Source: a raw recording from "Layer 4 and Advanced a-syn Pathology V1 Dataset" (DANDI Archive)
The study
Alpha-synuclein preformed fibrils, which seed Lewy-like aggregates, were injected into mouse primary visual cortex (V1), and neuronal calcium was imaged there in vivo: layer 4 at 3-6 months after injection, and other mice at a later stage.

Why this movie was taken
It is one of many recordings, not chosen for what it shows, so it may be uneventful. It is a spontaneous activity run in live Scnn1a-Cre:GCaMP8s mouse 1270, 5 months after injection; whether this mouse got fibrils or was a control is not stated. Two-photon imaging of GCaMP8s, a calcium indicator targeted mainly to layer 4 excitatory neurons; it brightens when they fire and does not label aggregates. Left: fluorescence, fixed contrast. Right: same field, dF/F above each pixel's 30th percentile in this clip, black 0% to white +61%; fine speckle is noise, embossed edges are tissue motion. Raw rate 10 Hz; 4 raw frames averaged per movie frame (0.4 s), so brief events are blunted. 150 frames, 0-59.6 s, an excerpt (raw frames 1070-1669 of 3000). Frames rigidly aligned (largest shift 2 px), smoothed; bleaching not corrected. Scale not recorded; the view may be rotated or mirrored.

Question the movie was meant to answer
What spontaneous calcium activity, if any, do the labelled V1 neurons show, where in the field, and how is it distributed over time and between cells?

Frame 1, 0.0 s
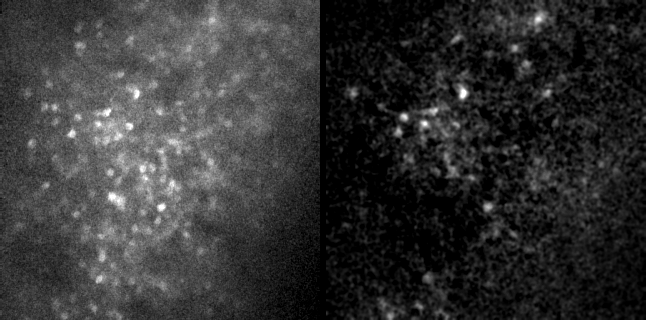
Layer 4 excitatory neurons are the main thalamic-input cells of V1: they receive visual drive from the thalamus, excite one another locally and pass activity on, chiefly to layer 2/3. In this mouse they carry GCaMP8s. Spikes open voltage-gated calcium channels, calcium binds the sensor and fluorescence rises, then falls as pumps and buffers clear the ion. With no stimulus-evoked drive under study, the run asks what these cells do spontaneously, under recurrent, thalamic and arousal-related input. In other work alpha-synuclein aggregates disturb synapses and excitability, but this mouse's treatment is unstated and the sensor cannot show aggregates, so nothing here can be assigned to pathology.

The network is already active, but sparsely. Many compact somata stand out against hazy neuropil, densest in a central band, yet only a dozen or so are clearly above their own baseline. The strongest lie in and just beside the upper part of the dense cluster, with others scattered beyond it, while most labelled neighbours stay near baseline. Bright resting fluorescence alone does not mean firing, since expression and focus also set it. Weak, diffuse elevation between the cells is probably neuropil or out-of-focus activity. One frame cannot tell whether the active cells began firing together or are in separate decays.

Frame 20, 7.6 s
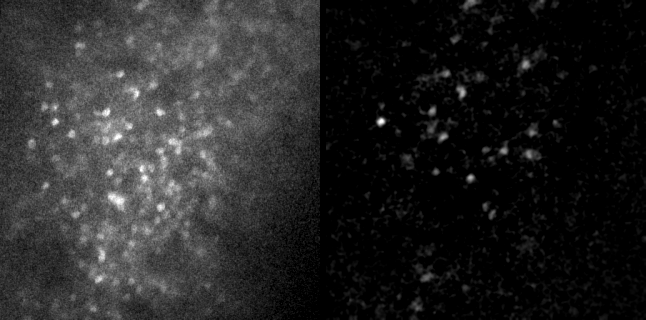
Layer 4 activity gathers into a set of somata that stay active together for seconds, with staggered onsets, while some early leaders drop out, which answers the question left open at the start. Several somata active in and beside the upper cluster at 0 s fade over about 3 s. A neuron lower in the cluster switches on by 1.6 s and stays near its peak to 6.8 s, and an upper-cluster soma climbs over about 3 s to a similar plateau. A cell on the cluster's outer flank steps up at 3.2 s and still leads at 7.6 s. The elongated soma above the cluster and a cell beyond its opposite upper side stay elevated for most of this time. GCaMP8s fluorescence falls by half in about 200 ms in mouse brain [PMC10060165], so these seconds-long plateaus probably reflect repeated firing or bursts.

Diffuse signal between cells rises around 2.4 and 6.4 s, then drops across the field by 7.6 s. Falling shared synaptic or arousal-related drive could explain this, but its spread into poorly labelled tissue means a field-wide change in brightness or focus could too. Several somata remain elevated after it, so their signals are not merely background.

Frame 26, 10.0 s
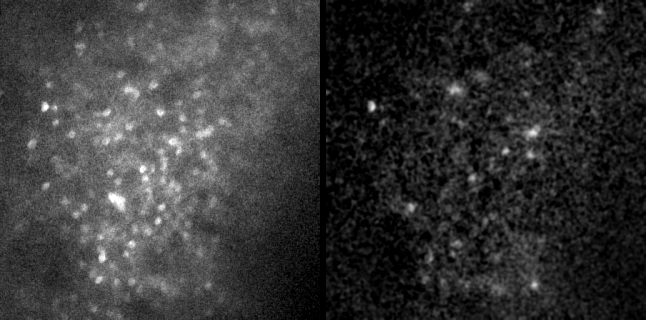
Layer 4 firing keeps changing hands, and nearby neurons follow separate time courses. The flank cell that led at 7.6 s falls to about a third of its peak by 9.2 s; a close neighbour then rises sharply at 10.0 s, when it is among the strongest responders. On the opposite side of the cluster, one soma is brightest around 8.0-8.4 s and declines, while the soma just above it strengthens from 8.8 s and stays elevated. Another neuron, at the lower edge on the flank side, switches on at 8.8 s and sags only slowly, much more slowly than GCaMP8s clears, so it probably keeps firing at a falling rate. Adjacency and order alone do not show that one cell drove the next.

The diffuse signal recovers from one side: it lifts in the lower tissue from about 8.0 s and reaches most of the field by 10.0 s. This could be synaptic activity spreading through neuropil, but it again includes poorly labelled tissue, so a slow change in tilt, focus or illumination remains possible.

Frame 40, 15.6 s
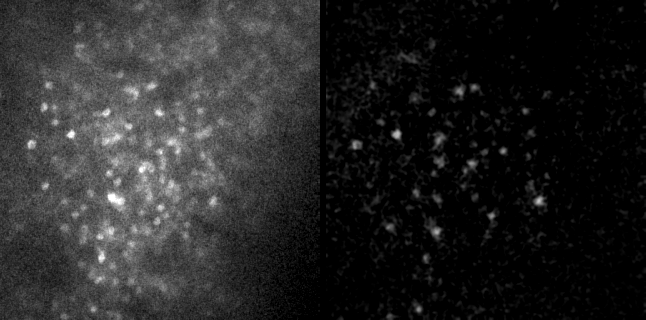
Layer 4 shifts from several waning cells to a broader, nearly coincident bout of activity. A group on the cluster's opposite side peaks together around 11.2 s and mostly declines by 12.8 s, though one of its somata stays raised into the next bout. The flank cell that led at 10.0 s is nearly quiet by 11.2 s, fires again around 12.4-12.8 s and is silent by 13.6 s. By then a different flank neuron is strongly active, along with scattered cells in the cluster; by 14.8 s more somata in the upper and middle cluster have joined, while the flank neuron stays bright before declining by 15.6 s. Shared thalamic, recurrent or arousal-related input probably recruits them, though their differing onsets and durations argue against one uniform event.

The neuropil haze at 14.8 s is strongest around these active cells, which favours a real synaptic contribution more than the earlier field-wide rises did. Its abrupt loss by 15.6 s extends into poorly labelled tissue, so a field-wide change in brightness or focus may still contribute. Several somata remain elevated, and one at the opposite edge becomes prominent.

The elongated "soma" noted earlier is probably two abutting cells: one end brightens as the other fades, then that other end brightens alone at 13.6 s.

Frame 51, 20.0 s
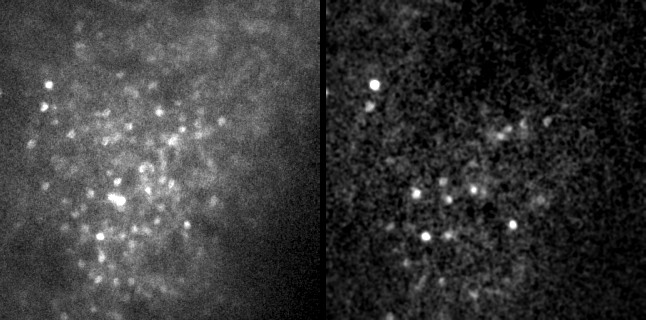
Layer 4 hands activity to a new, smaller set of neurons with mixed onsets. Most cells from the previous bout fade by 17.2 s. A soma at the outer upper margin of the labelled population, visible by 16.4 s, stays strongly active to the end, joined from about 18.8 s by its neighbour below. In the lower cluster, one soma wanes as a different cell beside it takes over by 18.4 s. Between 17.6 and 18.0 s, one neuron on the cluster's flank side and one on its opposite edge step up almost together and then hold a plateau, so they probably received excitation at the same moment and kept firing. Others, including the lower-cluster cell, climb over seconds, which suggests repeated or accelerating firing. Shared drive is therefore plausible for some cells, while the staggered starts leave room for independent inputs.

The haze appears low in the cluster around 17.6-18.0 s and stops near the edge of the labelled tissue, as local neuropil activity would; it is gone by 19.2 s and returns field-wide at 20.0 s. The leading somata remain bright without it, so their activity is real, though part of their final brightening comes from the background rise.

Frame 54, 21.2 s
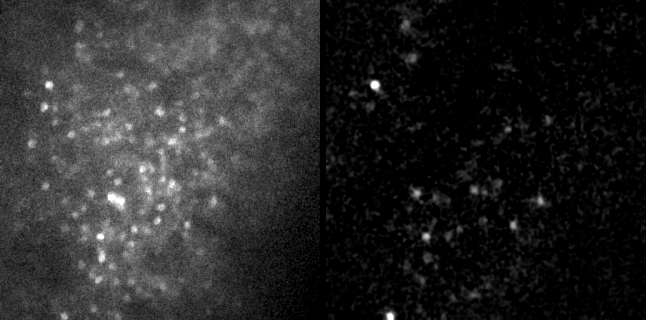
Layer 4 activity winds down across most of the recent group, while a few cells keep firing or begin to fire. In the lower cluster and on the flank, the somata that led at 20.0 s dim progressively over about a second, as expected when firing slows and calcium is cleared. A neuron farther out on the flank, barely elevated at 20.0 s, jumps at 20.4 s and then declines, so it probably fired a brief burst. The soma at the outer upper margin stays strongly active after its lower neighbour has faded, which separates their time courses despite their overlapping build-up.

The haze drops from 20.8 s, even in poorly labelled tissue, so lost background or a focus change may exaggerate the somatic declines. It cannot explain the cell at the lower edge of the field, which brightens against this fall to become one of the strongest. Two weaker spots near the upper edge also emerge, probably modest activity in other cells. Recruitment therefore remains cell-specific.

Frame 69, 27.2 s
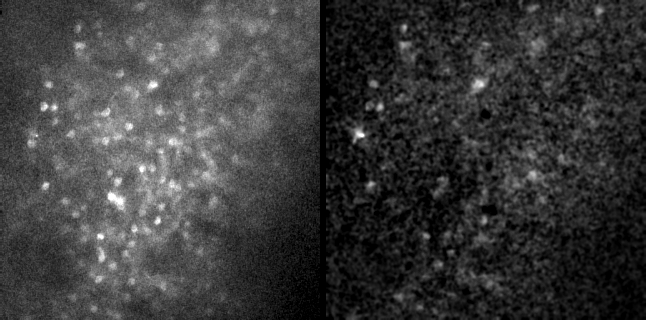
Layer 4 activity contracts to a few persistent neurons. The lower neighbour at the outer upper margin, faded at 21.2 s, is strongly active again by 22.0 s. It and the cell above stay elevated past 25 s and are weak by 26.4 s, while a lower-cluster soma is strong over much the same period. Renewed and sustained signals suggest repeated bursts, perhaps under shared input. The lower-edge cell decays by 23.2 s, and another lower-cluster neuron switches on by 24.8 s, then fades.

At 27.2 s, several cells brighten together, including one above the cluster, amid field-wide haze. Two somata stand out as dark spots because they sit below their own baseline while the tissue around them brightens. Both had dimmed before the haze arrived, and one was a recently active cell winding down, so falling calcium explains them at least as well as a focus shift. The irregular outer-flank signal builds from 26.0 s around a point-like core beside a dim soma and shows a short arm at 27.2 s, so it may be a neurite or a partly out-of-plane cell.

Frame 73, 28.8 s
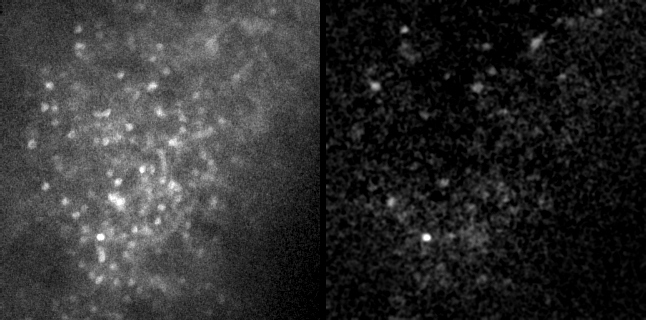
Layer 4 firing now appears mainly above the dense cluster and on its flank, where neurons take brief, staggered turns before one lower-cluster cell dominates. The cell above the cluster peaks at 27.6 s, stays elevated through 28.4 s and weakens by 28.8 s. Two close neighbours in the outer upper tissue rise together at 27.6 s, but one fades within a second while the other lasts to 28.4 s. A neuron farther out also lights up at 27.6 s and decays over about a second, as expected of a short burst followed by calcium clearance. Another near the upper edge peaks around 28.0-28.4 s. The soma at the outer upper margin, weak at 28.0 s, fires again by 28.4 s. The lower-cluster soma, modestly raised at 28.0 s, also switches on by 28.4 s and becomes the strongest responder. These rises while the field-wide haze is falling point to real firing.

One of the dark somata returns to baseline by 28.0 s. The irregular flank signal loses its bright core within one frame and fades by 28.8 s. At 28.8 s the remaining haze lies mainly in the lower cluster, perhaps as local neuropil activity.

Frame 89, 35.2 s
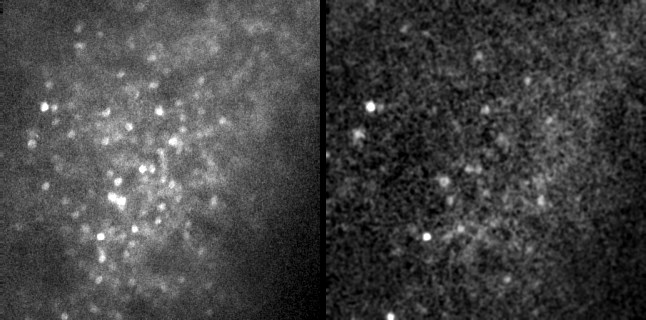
Layer 4 moves from a brief lull into sustained firing by three well-separated neurons. The lower-cluster soma that led at 28.8 s falls to weak signal by 30.0 s, then recovers by 32.0 s and stays strongly elevated, which suggests a fresh bout of repeated spikes. The neuron at the lower edge switches on at 31.6-32.0 s and remains bright. On the outer flank, one cell of an adjacent pair is weakly active at 30.0-30.8 s, but its partner then rises by 33.2 s and becomes a leading responder, again showing cell-specific recruitment. Shorter bouts run alongside: a soma near the upper edge is among the strongest at 31.6 s, and a lower-cluster neighbour of the first leader is active around 33.2-34.8 s. A soma above the cluster stays moderately raised from about 32.4 s. The three leaders overlap, so they may share excitatory drive, but their onsets differ.

The haze vanishes field-wide at 30.0 s and returns first in the lower tissue, as before 10.0 s. It reaches poorly labelled tissue, so it is not only neuropil. The lull itself is real, since few somata then stand clear of their own surroundings. The weaker somata that brighten at 35.2 s, as haze rises again, are less certain.

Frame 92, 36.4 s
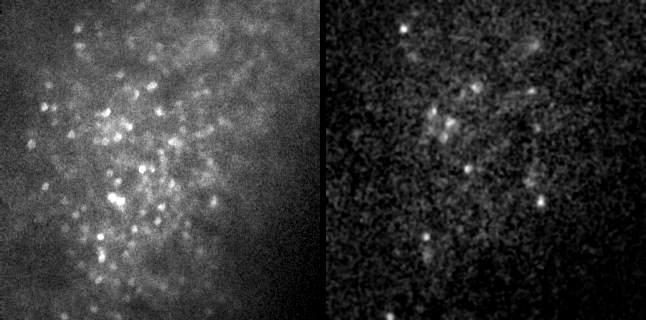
Layer 4 hands firing from the three separate leaders to a fresh set of neurons, including a local group in the upper cluster. The outer-flank leader fades over about a second and the lower-cluster soma weakens by 36.4 s, as expected when firing slows and calcium is cleared, while the lower-edge cell stays elevated. On the opposite flank, a neuron already moderately raised at 35.2 s jumps at 35.6 s and holds nearly that level to 36.4 s, so it is probably firing repeatedly. A soma at the upper margin switches on at 35.6 s and stays active.

In the upper cluster, one soma appears at 35.6 s and close neighbours strengthen through 36.4 s, with diffuse signal around them at 36.0 s. Shared local or thalamic input could recruit such neighbours together. The field-wide haze falls meanwhile, lower tissue first, so it cannot explain their rise. One mid-cluster soma also strengthens as its adjacent partner fades, so recruitment remains cell-specific.

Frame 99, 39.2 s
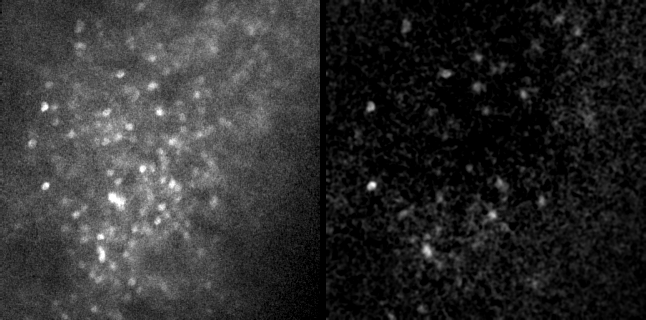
Layer 4's local upper-cluster bout breaks up over two to three seconds, and firing passes outward to the flank and down to the lower cluster. The upper-cluster neighbours stop at different times: one is nearly gone by 37.2 s, the first to appear holds a plateau to 38.4 s, and a third keeps rising to about 37.6-38.0 s before it fades. Shared input may have recruited them, but they did not stop together. The soma just above them peaks at 37.2 s and then decays slowly, while the upper-margin and opposite-flank cells also wane. In the lower cluster, one soma rises briefly around 36.8-37.2 s; lower still, activity shifts between two adjacent cells.

On the outer flank, one cell of an adjacent pair is elevated by 38.4 s and stays bright. A separate flank neuron jumps at 39.2 s to become one of the strongest, probably a fresh burst, since the haze is falling. A lower-cluster soma also switches on at 38.8 s within diffuse signal, possibly local neuropil activity. The haze again favours lower tissue before the middle darkens at 39.2 s, so a background change may exaggerate the final upper-cluster quiet.

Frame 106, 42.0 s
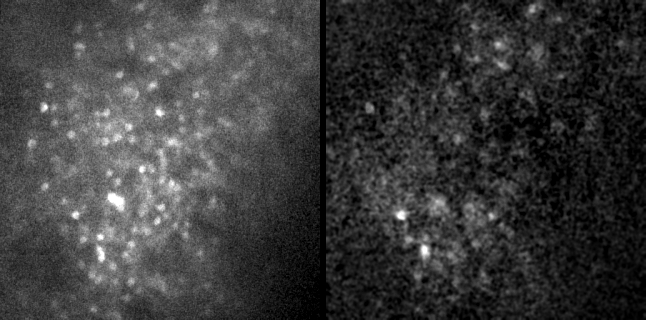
Layer 4 firing drains from the outer flank and settles in the lower cluster, with a second local group emerging above the cluster. The flank neuron that jumped at 39.2 s dims within 0.4 s and is near baseline by 40.8 s, consistent with a brief burst followed by calcium clearance. The other flank cell outlasts it slightly. By contrast, one lower-cluster soma stays strongly elevated throughout, which GCaMP8s kinetics suggest requires repeated spikes. Across the cluster from it, another persists to 41.6 s, while a nearby cell is active only around 40.8-41.2 s. A soma on the cluster's flank side, weak until 41.2 s, rises at 41.6 s and is among the strongest by 42.0 s.

At 41.6 s, diffuse signal forms separate patches above the cluster and in its upper part while tissue between and beside them stays dark. That pattern favours local neuropil activity over uniform focus drift. Several somata within the patch above the cluster remain raised at 42.0 s, so shared local input probably recruits them.

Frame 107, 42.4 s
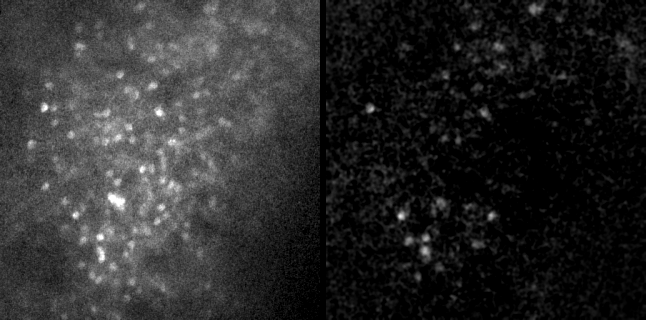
Layer 4 firing in the lower cluster changes little, except that one close neighbour of the long-active soma begins to fire. As the field-wide haze collapses, the cluster's active cells stand out more sharply. The long-active soma dims a little even relative to its surroundings, so its firing may have slowed, whereas the flank-side soma that rose at 41.6 s holds its level above the local background and is probably still firing. The neighbour just above the long-active cell rises against the falling haze. Another neighbour, a soma across the cluster, one in the upper cluster and an outer-flank neuron look clearer mainly because the tissue around them has darkened. One 0.4 s step cannot show that one cell drove another.

The haze falls even in poorly labelled tissue, so lost background accounts for much of the leaders' apparent decline. Above the cluster, the patch thins to weak somata while the cell near the upper edge stays active, so that local bout is probably waning.

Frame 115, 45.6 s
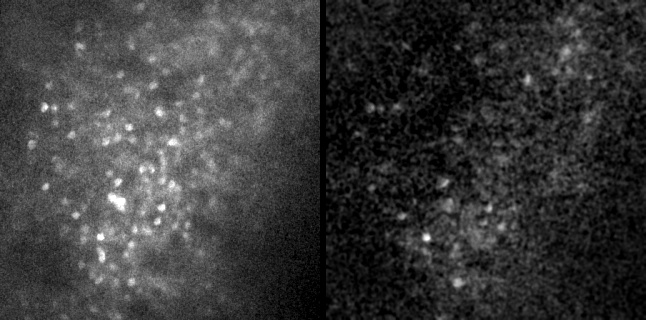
Layer 4's lower-cluster firing passes between adjacent cells while a new group becomes active beyond the cluster's opposite upper side. The long-active lower-cluster soma fades and is near baseline by 45.2 s, but one of its close neighbours, weak around 43.6-44.0 s, recovers by 44.4 s and becomes the strongest responder at 45.6 s, probably through a fresh burst. The flank-side soma stays bright to 44.0 s and then declines, so its dimming at 42.4 s did not end its firing. Two cells higher in the lower cluster and one near its lower margin strengthen from about 44.4 s, and the outer-flank neuron brightens again at 44.4 s before weakening.

Beyond the opposite side, diffuse signal from 44.0 s resolves by 45.2 s into a soma and several nearby spots. Shared input could recruit them, though a focus shift may also bring them into view. A compact haze patch in the lower cluster at 45.6 s suggests local neuropil activity, but haze also rises across the surrounding tissue.

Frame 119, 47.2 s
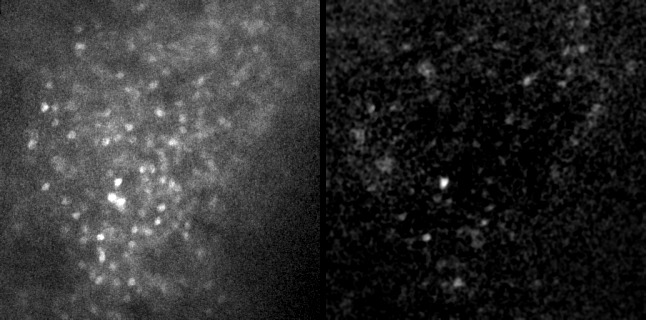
Layer 4 activity in the lower cluster narrows to one dominant neuron as firing passes up from the earlier leader. The higher of the two lower-cluster somata, already raised at 45.6 s, climbs to near its peak by 46.4 s and remains strong at 47.2 s. Its rise and plateau while haze falls point to real, probably repeated firing. The former leader stays bright through 46.8 s, then dims within 0.4 s, as expected when spiking slows and calcium is cleared. The two overlap for over a second, so this is not a strict relay. The lower-margin cell remains moderately raised, while others nearby fade.

The compact neuropil patch shrinks gradually, consistent with waning local synaptic activity. Beyond the cluster's opposite upper side, diffuse signal fades early but one soma persists, separating its activity from the group's. At 47.2 s the middle of the field darkens as broad, soft spots appear on the outer flank and above the cluster; these may be out-of-focus cells or neuropil, and a focus shift could contribute.

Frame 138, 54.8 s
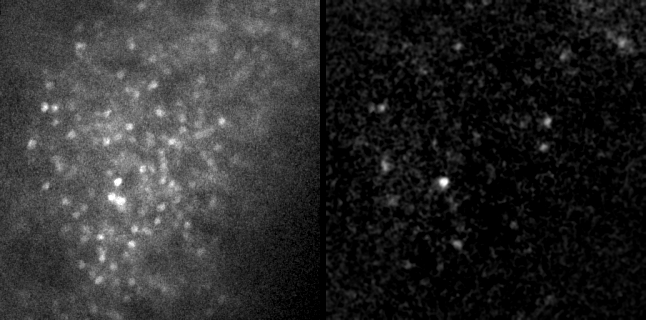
Layer 4 firing thins to a few scattered neurons, while the dominant lower-cluster cell fires in renewed bouts. That soma stays strong at 48.4 s, weakens by 51.2 s, then recovers by 52.4 s and remains raised as the haze reaches a low at 53.6 s. Repeated bursts explain this better than one slow calcium decay. The neighbour just below it, the upper of two abutting somata that are always bright, is strongly active from 47.6 to 48.8 s and faint by 49.6 s; the dominant cell stays raised throughout, so the two fire together, not in alternation. The lower-cluster soma that led at 45.6 s fires again from 48.0 to about 50.8 s, with a cell beside it joining at 49.2-49.6 s, before both fade.

Firing then appears farther out. Beyond the cluster's opposite upper side, one cell peaks around 52.8 s and wanes, while two lower down are active together from 52.8 s and stay raised, perhaps under shared input. On the outer flank, activity shifts from one cell of an adjacent pair to the other. One soft flank spot seen at 47.2 s sharpens into a probable soma at 48.4 s, so it was not only neuropil, though focus may have helped.

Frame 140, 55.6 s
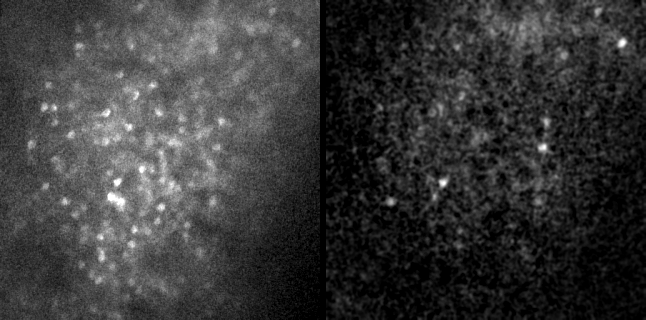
Layer 4 firing shifts toward neurons beyond the cluster's opposite side as the dominant lower-cluster cell weakens. The two cells active together there now diverge: the lower one strengthens at 55.2 s and stays strong at 55.6 s, while the upper one peaks at 55.2 s and then fades. Any input they share therefore does not fix their firing, and the lower cell probably fired a fresh burst. The dominant soma holds through 55.2 s, then dims but remains clearly raised. An outer-flank neuron, only diffusely elevated at 54.8 s, is brighter at 55.2 s and holds as the adjacent pair farther up goes quiet. Far out beyond the cluster's opposite upper side, an already raised cell brightens sharply at 55.6 s.

The haze returns field-wide at 55.6 s, strongest in the upper tissue, so it may add to the far cell's jump. The dominant soma seems to change outline mainly because its neighbour just below is becoming active again, and a ring-like profile in the upper cluster surrounds a labelled soma that is beginning to brighten. The lower cell and outer-flank neuron began rising before the haze, so their activity is more secure.

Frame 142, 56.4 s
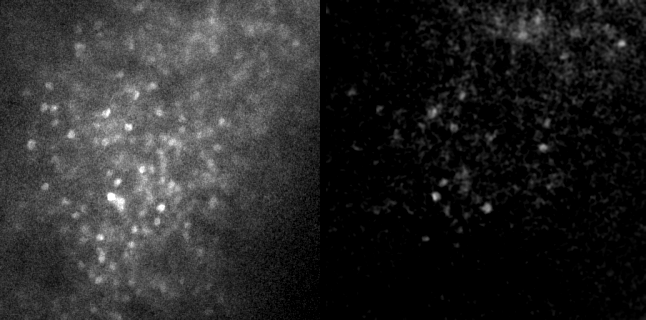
Layer 4 firing in the lower cluster returns from the dominant soma to its neighbour just below, while other cells within the cluster are recruited. The neighbour, faint at 55.6 s, rises by 56.0 s and holds, as the dominant cell fades over two steps. A soma across the lower cluster, weak at 56.0 s, becomes one of the strongest at 56.4 s. These cells brighten while the surrounding haze collapses, so they are probably firing fresh bursts. In the upper cluster, the ring-like profile fills in as a bright soma by 56.0 s, so it was probably at least partly an active cell, not only a focus or position shift. Two nearby cells also stand out at 56.4 s, perhaps through shared input.

The outer-flank neuron is lost by 56.0 s, while the leader beyond the opposite side and the far upper cell decline gradually, consistent with calcium clearance. The haze disappears from the lower tissue first, so focus drift may exaggerate these falls; a compact upper-edge patch persists, possibly local neuropil activity.

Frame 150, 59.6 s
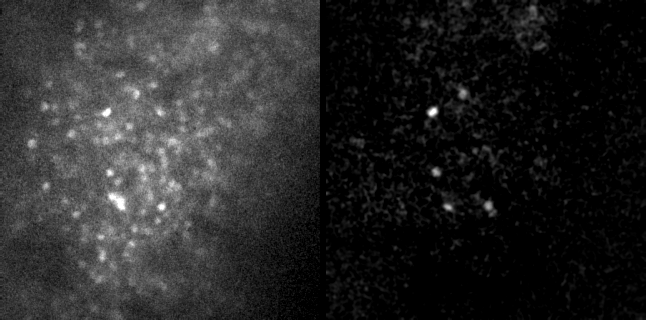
Layer 4 ends the excerpt with firing concentrated in a few separated somata. The upper-cluster soma, already raised at 56.4 s, brightens by 56.8 s, is a leader from 57.2 s and stays strong to the end. It holds a plateau for over two seconds with almost no haze, so sustained firing, probably repeated bursts, explains it better than background or focus. The soma across the lower cluster stays strong from 56.8 to 58.0 s, then declines but remains raised. In the lower cluster, the formerly dominant cell and its neighbour below are both quiet by 57.6 s, while a different cell, at the lower end of the always-bright abutting pair, switches on at 56.8-57.2 s and stays moderately active. A soma just above the formerly dominant cell appears by 59.2 s and strengthens by 59.6 s, probably a fresh burst. The leader beyond the opposite side and the far upper cell fade out.

Across the minute, spontaneous activity is sparse and commonest in the cluster: on average about 8 of the 75 most responsive cells stand clear of their surroundings at once. Bouts are staggered and often recur, with occasional local overlap, but across the field the cells coincide no more than independent cells would. Shared input to particular neighbours remains plausible.

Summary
Layer 4 excitatory neurons receive thalamic input and excite one another. Repeated spikes admit calcium, brightening GCaMP8s for as long as firing outpaces clearance. Over this minute, a small, changing subset of the labelled cells was active at any moment, on average about 8 of the 75 most responsive. Scattered cells in and beyond the upper cluster were raised at 0 s, and a set of overlapping plateaus held from about 3 to 7 s. Activity then changed hands, broadened around 13.6-14.8 s, restarted in new cells near 18 s, and shrank to a few by 21-27 s. After a lull near 30 s, three separated neurons sustained firing to about 35 s. An upper-cluster group overlapped from 36 to 38 s, followed by outer-flank and lower-cluster bouts from 39 to 46 s. One lower-cluster soma dominated around 47 s and fired again from 52 s; an upper-cluster soma led at 59.6 s. GCaMP8s halves in about 200 ms in mouse brain [PMC10060165], so seconds-long elevations suggest repeated spikes. A recurring haze brightens quiet somata and poorly labelled tissue by nearly the same factor without blurring them, so most of it is probably a field-wide brightness change, with local neuropil activity added in places.

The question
The movie answers it largely. Spontaneous activity is clear: isolated somata rise well above baseline while neighbours stay quiet (21.2, 47.2 and 59.6 s). It is sparse, commonest in the dense cluster, and also present on both flanks and at the margins. Cells take staggered turns lasting from under a second to more than ten seconds, and many recur: the upper-cluster leader at 59.6 s was also active at 36.4 s. Local overlap is best seen at 36.4 s. Once the local background is removed, cells coincide no more than time-shifted copies of themselves, so population synchrony is not supported here; a weak rise shared by the whole field would escape this test. Averaging blunts brief events, spikes cannot be counted, and effects of alpha-synuclein cannot be assessed.

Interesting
1. Two abutting lower-cluster somata are among the brightest cells throughout, yet they behave differently. The upper one is often near baseline but fires strongly around 48 s, to at least 61% dF/F, and again at 14.8 and 56 s; the lower one stays below about 30%. High expression or resting calcium could set their constant brightness, and the lower cell might be silent or firing almost steadily, which the percentile baseline would hide. The difference is clear, the cause unknown. Lifetime calcium imaging or targeted recording would tell, with aggregate staining afterwards.

2. Upper-cluster neighbours brighten together at 35.6-36.4 s as haze falls, then stop at different times up to about 38.8 s. This could be a local ensemble sharing thalamic or recurrent input. The overlap is secure, but over the minute two of its leading members do not correlate beyond chance (r about 0.3), so an ensemble is unproven. Test for recurrence across the full recording, then map connections.

3. This minute shows no more co-activity than chance, yet another spontaneous run from the same mouse shows clear population bouts under the same measure. Arousal or movement state could switch layer 4 between the two modes, or a different imaging field could explain it; confidence is low. Pupil and running records alongside the full 10 Hz traces would test it.

